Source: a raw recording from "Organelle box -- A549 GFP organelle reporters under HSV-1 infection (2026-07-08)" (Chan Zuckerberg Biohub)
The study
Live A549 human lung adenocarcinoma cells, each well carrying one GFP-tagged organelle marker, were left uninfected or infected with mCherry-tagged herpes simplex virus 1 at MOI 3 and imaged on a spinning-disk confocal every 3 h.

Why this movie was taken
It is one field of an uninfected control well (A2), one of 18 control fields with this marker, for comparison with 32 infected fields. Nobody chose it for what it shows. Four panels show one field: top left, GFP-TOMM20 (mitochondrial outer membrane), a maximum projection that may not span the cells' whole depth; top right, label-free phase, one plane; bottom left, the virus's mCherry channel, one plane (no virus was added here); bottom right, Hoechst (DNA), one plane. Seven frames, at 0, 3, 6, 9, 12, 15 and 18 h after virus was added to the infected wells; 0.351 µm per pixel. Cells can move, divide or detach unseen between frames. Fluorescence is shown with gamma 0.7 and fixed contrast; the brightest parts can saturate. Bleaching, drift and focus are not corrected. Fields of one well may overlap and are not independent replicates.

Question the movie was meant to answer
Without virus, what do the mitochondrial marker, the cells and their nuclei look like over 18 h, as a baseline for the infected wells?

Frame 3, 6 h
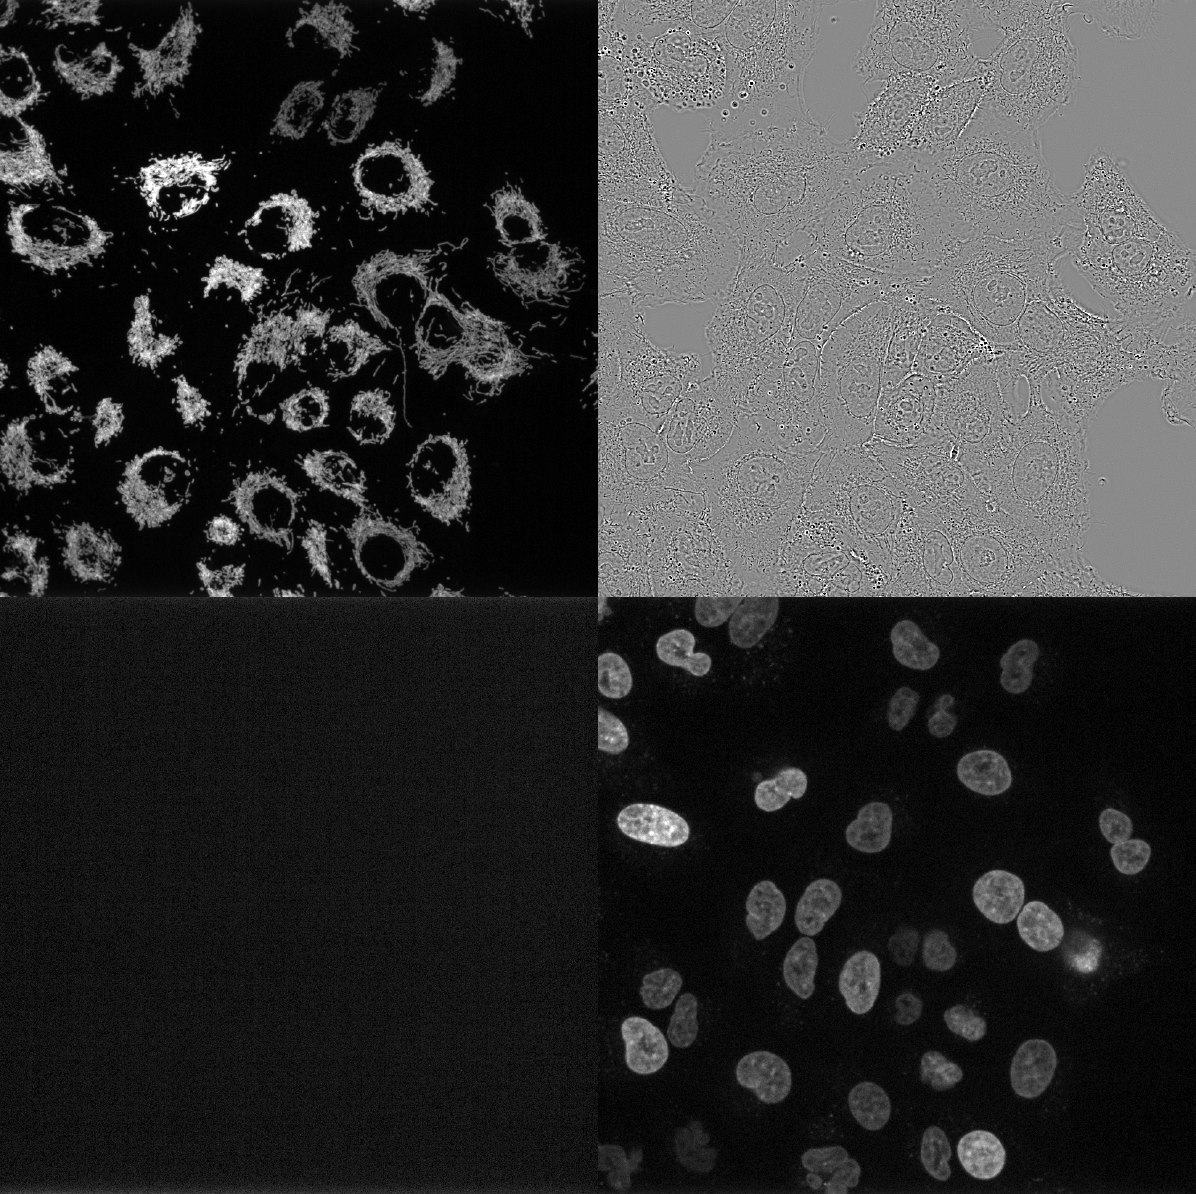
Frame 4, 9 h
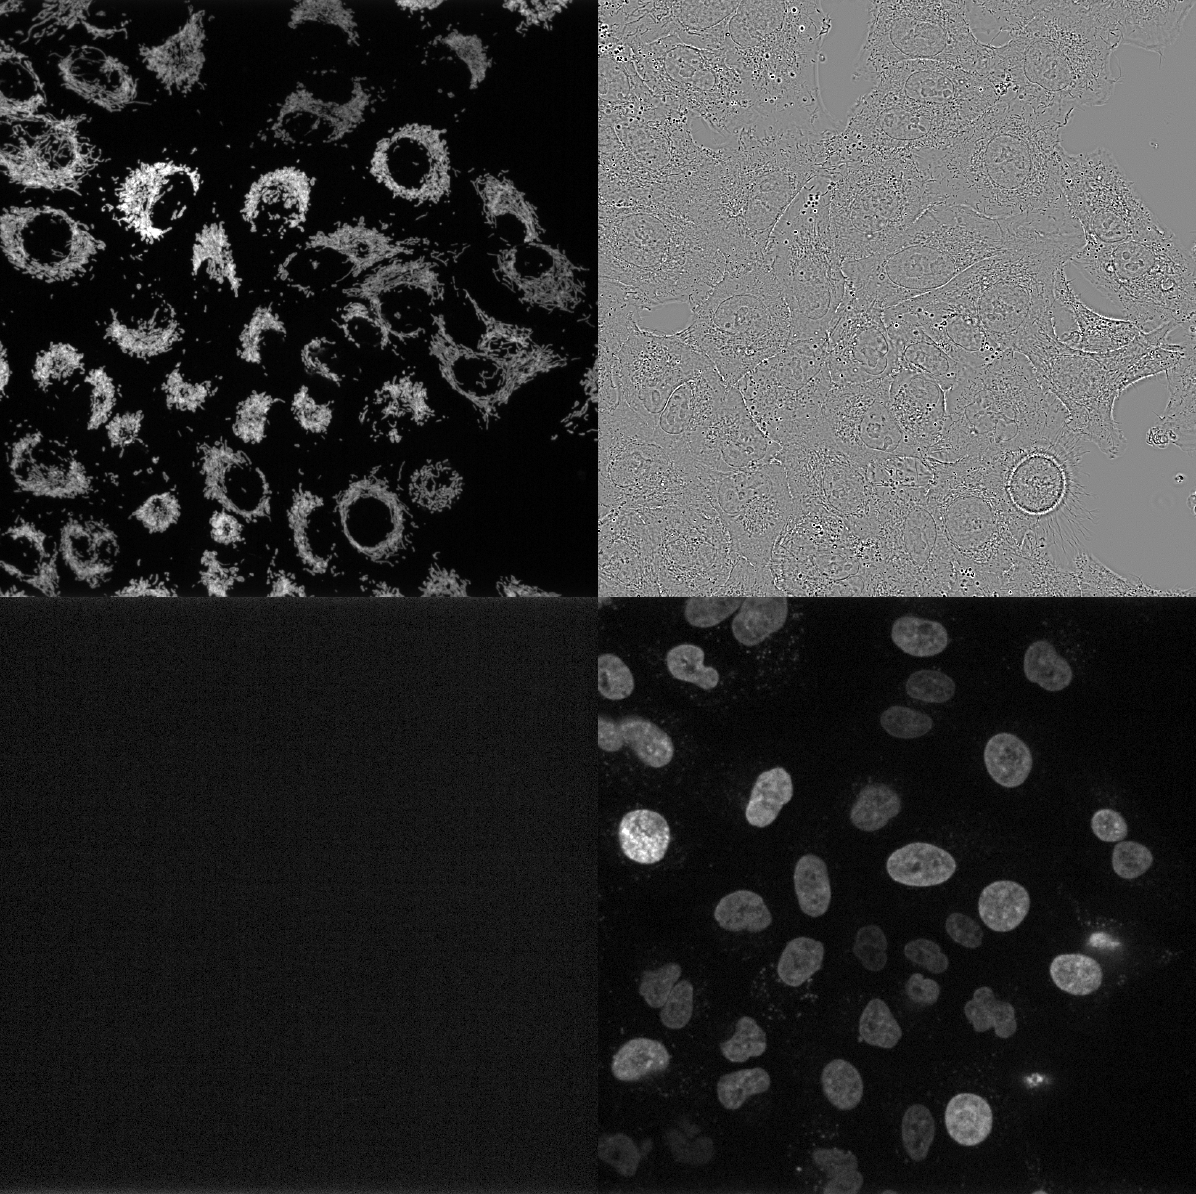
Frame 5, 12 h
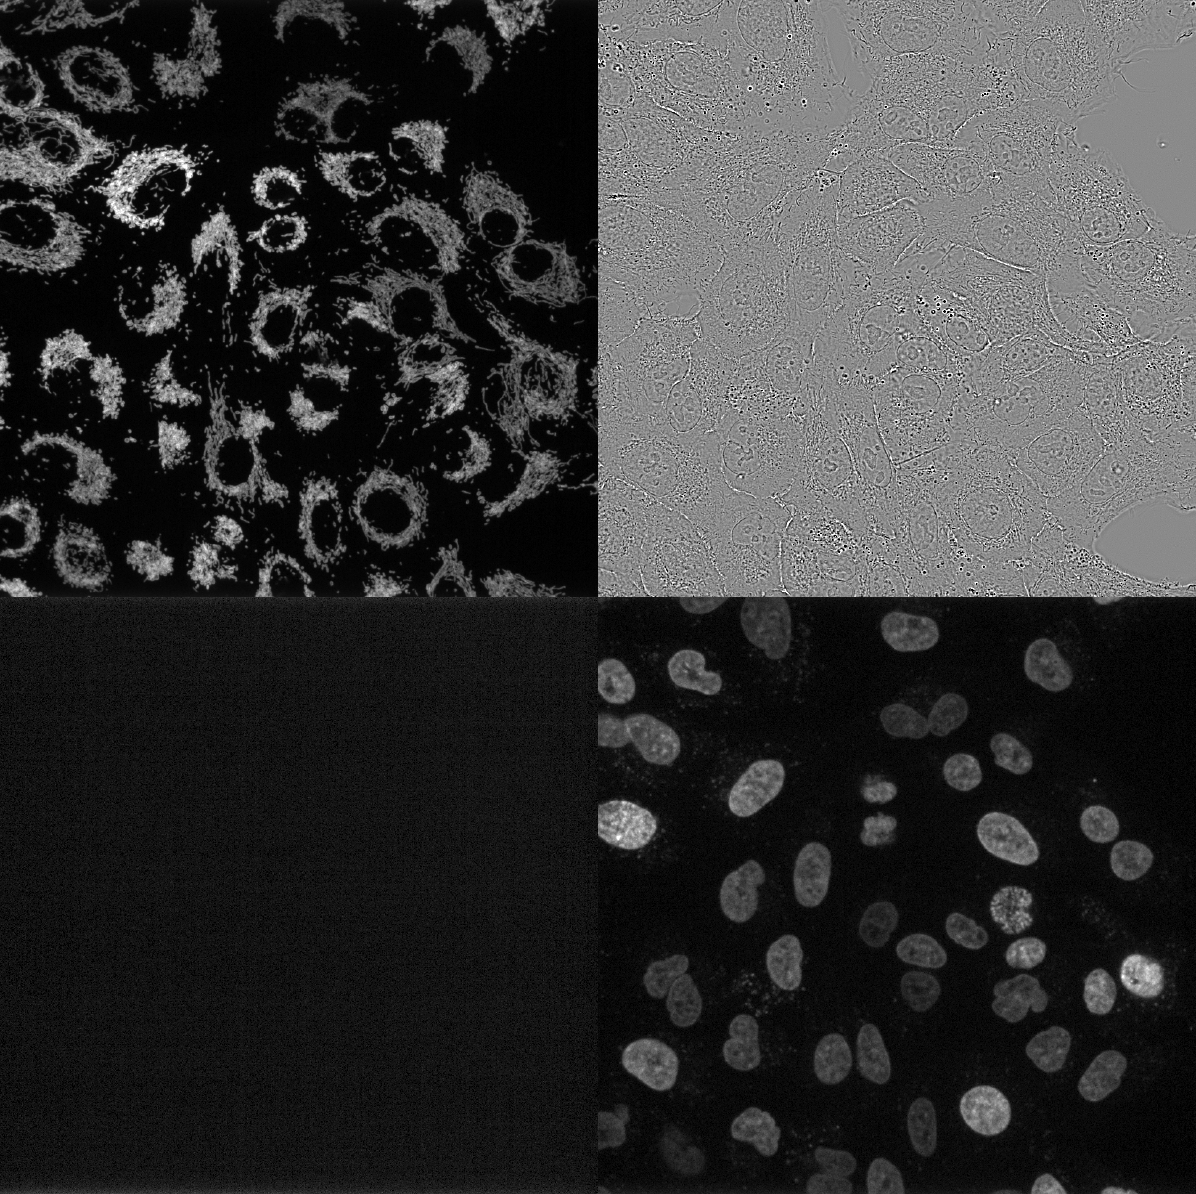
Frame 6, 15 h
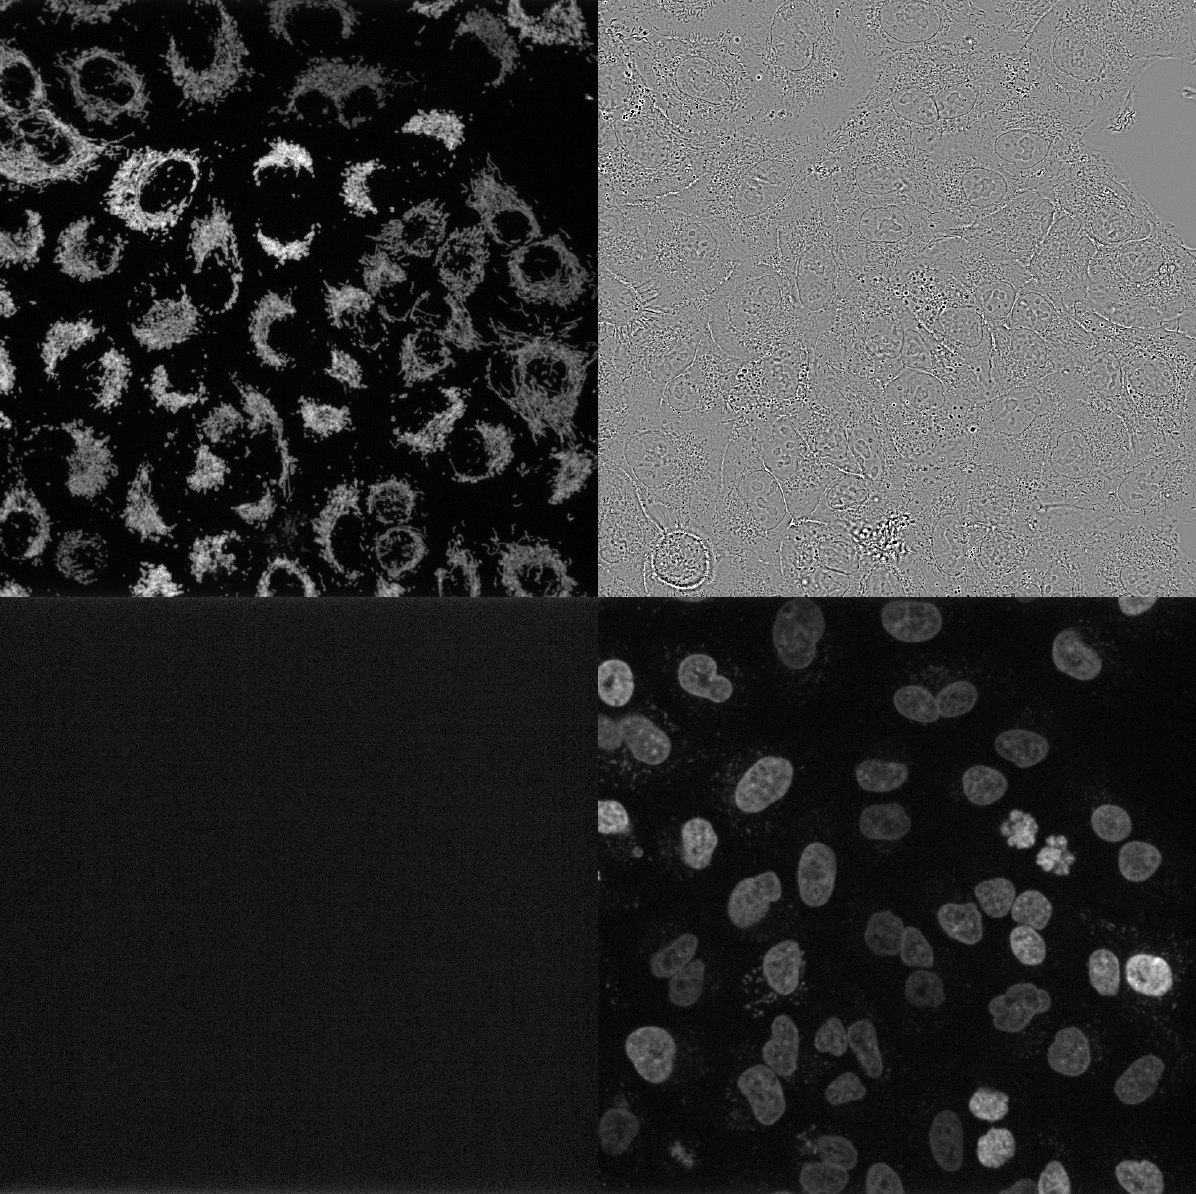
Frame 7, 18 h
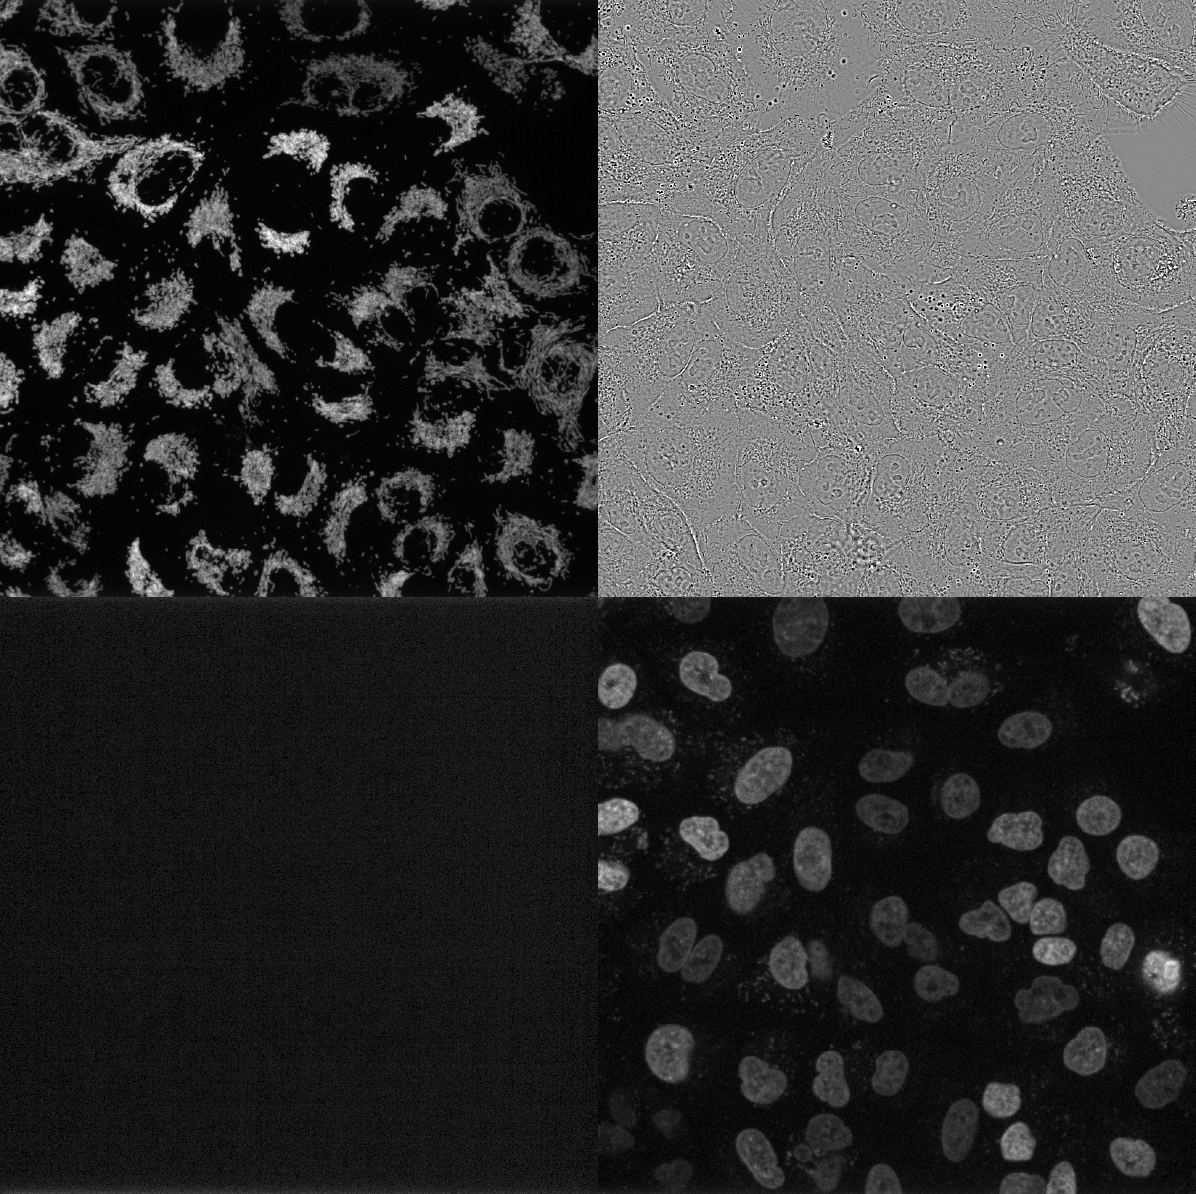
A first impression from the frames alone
Newly divided sisters shift mitochondria from perinuclear rings to mirror-image outer caps and keep them there. Seen: two small cells with mitochondria around facing, irregular nuclei at 12 h have caps on opposite outer sides at 15 h, with an almost mitochondria-free zone between them, and still do at 18 h. Per the earlier notes, a second pair does the same from 15 to 18 h and a third does not. Known: mitochondria can ride microtubule tips away from the division plane at cytokinesis. What is less expected is that here the outward shift follows nuclear reformation and lasts at least 3 h. Inference: centrosomes and their microtubules sit on the outer sides in early G1, or the sisters migrate apart with mitochondria in a fixed front or rear position.

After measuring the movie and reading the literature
New sister cells favour mitochondria on outer sides
In four films of uninfected lung cancer cells, both newly divided sisters had their mitochondria mainly on the sides facing away from each other in 25 of 42 pairs, more often than unrelated neighbours did, and the average tendency lasted about six hours; the cause was not tested.

What could not be tested comes first. No centrosome, microtubule or Golgi marker was filmed, frames are 3 h apart, and GFP is a projection that may miss depth. So the cause, the exact timing and any mitochondrial specificity are open. Three results also went against a strong claim: the ring-to-cap shift is not general (17 of 28 pairs rise, p=0.16), the both-sisters-outward count at +6 h is not significant (7 of 17, p=0.06), and field A2_1 shows no excess of such pairs (3 of 9 against 41% expected).

The first reader's pair is real. One bright cell at 9 h becomes two cells with small lumpy nuclei at 12 h. By 15 h the nuclei have more than doubled in area and the caps lie 1° and 12° from exactly outward; at 18 h, 19° and 4°. A second pair passes from rings at 15 h to outward caps at 18 h. Another, from a metaphase at 9 h, keeps both caps on the same side for 6 h.

Over four control fields I scored 42 divisions. At first sight both sisters point within 60° of outward in 25 of 42, against 38% of unrelated pairs at the same distance (p=0.004); 17 of 42 do not. At +3 h it is 14 of 28 against 30% (p=0.017). The mean outward bias is still clear at +6 h (0.56 against 0.19) and unresolved at +9 h. Leaving out the movie that suggested the idea, it is 19 of 32 against 40% (p=0.017). Matching by movie or polarity strength, or using a mask without brightness, does not remove it.

Crowding contributes: strangers also repel caps somewhat, and a stranger nearer than the sister scores 0.25 against 0.37 for the sister. But the sister effect is larger in 33 of 42 divisions. Moving apart may contribute too; caps weakly agree with later movement, yet intervals with little separation also end outward. In the named pair, phase suggests that nuclei sit towards the shared side with granular cytoplasm outside, which hints at whole-cell polarity. That is one pair, by eye.

The record has no paper. The nearest paper I opened, PMC4538849, shows mitochondria carried to the daughter periphery at the end of mitosis by Miro and CENP-F. What remains as new is the direction relative to the sister and its persistence for hours in these A549 fields. Ten keyword searches cannot show that nobody has reported it. Blind scoring at minute intervals with a centrosome marker and full depth would decide.

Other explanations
1. Sisters migrating apart with caps in front (about 35%; can act together with the above). For: separation grew in 43 of 58 intervals; caps weakly agree with later pair-relative movement (mean cos 0.26, n=116; 0.35 for 40 moves above 3 µm). Against as sole cause: 24 intervals with under 3 µm change still end with outward cosine 0.57. That subset was not compared with matched strangers, and these a check figures include the two pairs later dropped where they had follow-up frames.
2. Contact or crowding excludes mitochondria from any shared side (a real contributor; about 15-20% as whole account). For: strangers at 25-40 px score 0.49, matched null is 0.34, sideways strangers 0.29, and nearer strangers 0.25 against 0.37 for the sister. The stranger pool probably contains sisters that divided before filming. Against: the excess over matched strangers.
3. Persistence of mitochondria-specific Miro/CENP-F transport from cytokinesis (about 15%). For: known timing and direction. Against: several compact-nucleus pairs have rings first. Not tested.
4. Projection and geometry. GFP is a maximum projection that may miss depth, while Hoechst and phase are single planes. Missing depth in tall young cells, or mitochondria over the nucleus (excluded by the ring), could turn true three-dimensional layouts into rings or caps and could fake part of the ring-to-cap change (not excluded). It should not by itself orient caps away from a sister in the plane, unless height or tilt is systematically different on the shared side, which I cannot check (about 10% for a material share). Resizing and gamma do not explain it (mask test).
5. Wrong sisters, or selection in unblinded scoring (under 10% as full account): strict list 13 of 23.

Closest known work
Nearest, opened: PMC4538849 (Kanfer 2015; passages read). Mitochondria ride growing microtubule tips towards the daughter periphery at the end of mitosis via Miro/CENP-F, and G1 cells inherit spreading defects. Same: outward movement at mitotic exit with effects into G1. Left as new: cap direction measured against the sister axis, and its persistence at 3 h spacing; the passages I read measure radial spreading instead.
PMC3749163 (Lawrence and Mandato 2013; passages read): in HeLa mitochondria gather at the furrow and leave the poles until late cytokinesis. Same: symmetric between sisters. Differs: opposite direction, earlier stage.
PMC4228054 (Myo19, 2014; passages read): mitochondria go to opposite spindle poles when Myo19 or actin is lost. Same: opposed polar placement. Differs: anaphase, perturbed cells.
PMC8186483 and PMC4812650: abstracts only, not opened; neither abstract reports early-G1 caps.
A classical report that sister 3T3 cells can be mirror images is recalled from memory only; a title search did not find it. It is a lead, not a test, and could remove much of the novelty.

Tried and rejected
The first segmentation split dim nuclei; the second was used, with some imperfect pair-frames remaining. Sister lists came from Hoechst-only sheets, but I had already seen merged images, so scoring was not blind. Edge-cut pairs, multipolar mitoses and ambiguous lineages were skipped. Two non-GFP pairs were removed after the gallery. Figures from checks include those two at first sight only (they had no follow-up), and pool several frames per division where a cell count is given; a check replaces them with one value per division. Rejected: that every pair goes from ring to cap (17 of 28 rise, p=0.16); that neighbour avoidance is the whole account. A line in a check ('42 of 84 individual sisters') is a boolean-addition bug and is not used. P-values treat divisions as independent and reuse the stranger pool, so they are optimistic; no correction for multiple tests. Infected fields were not scored.

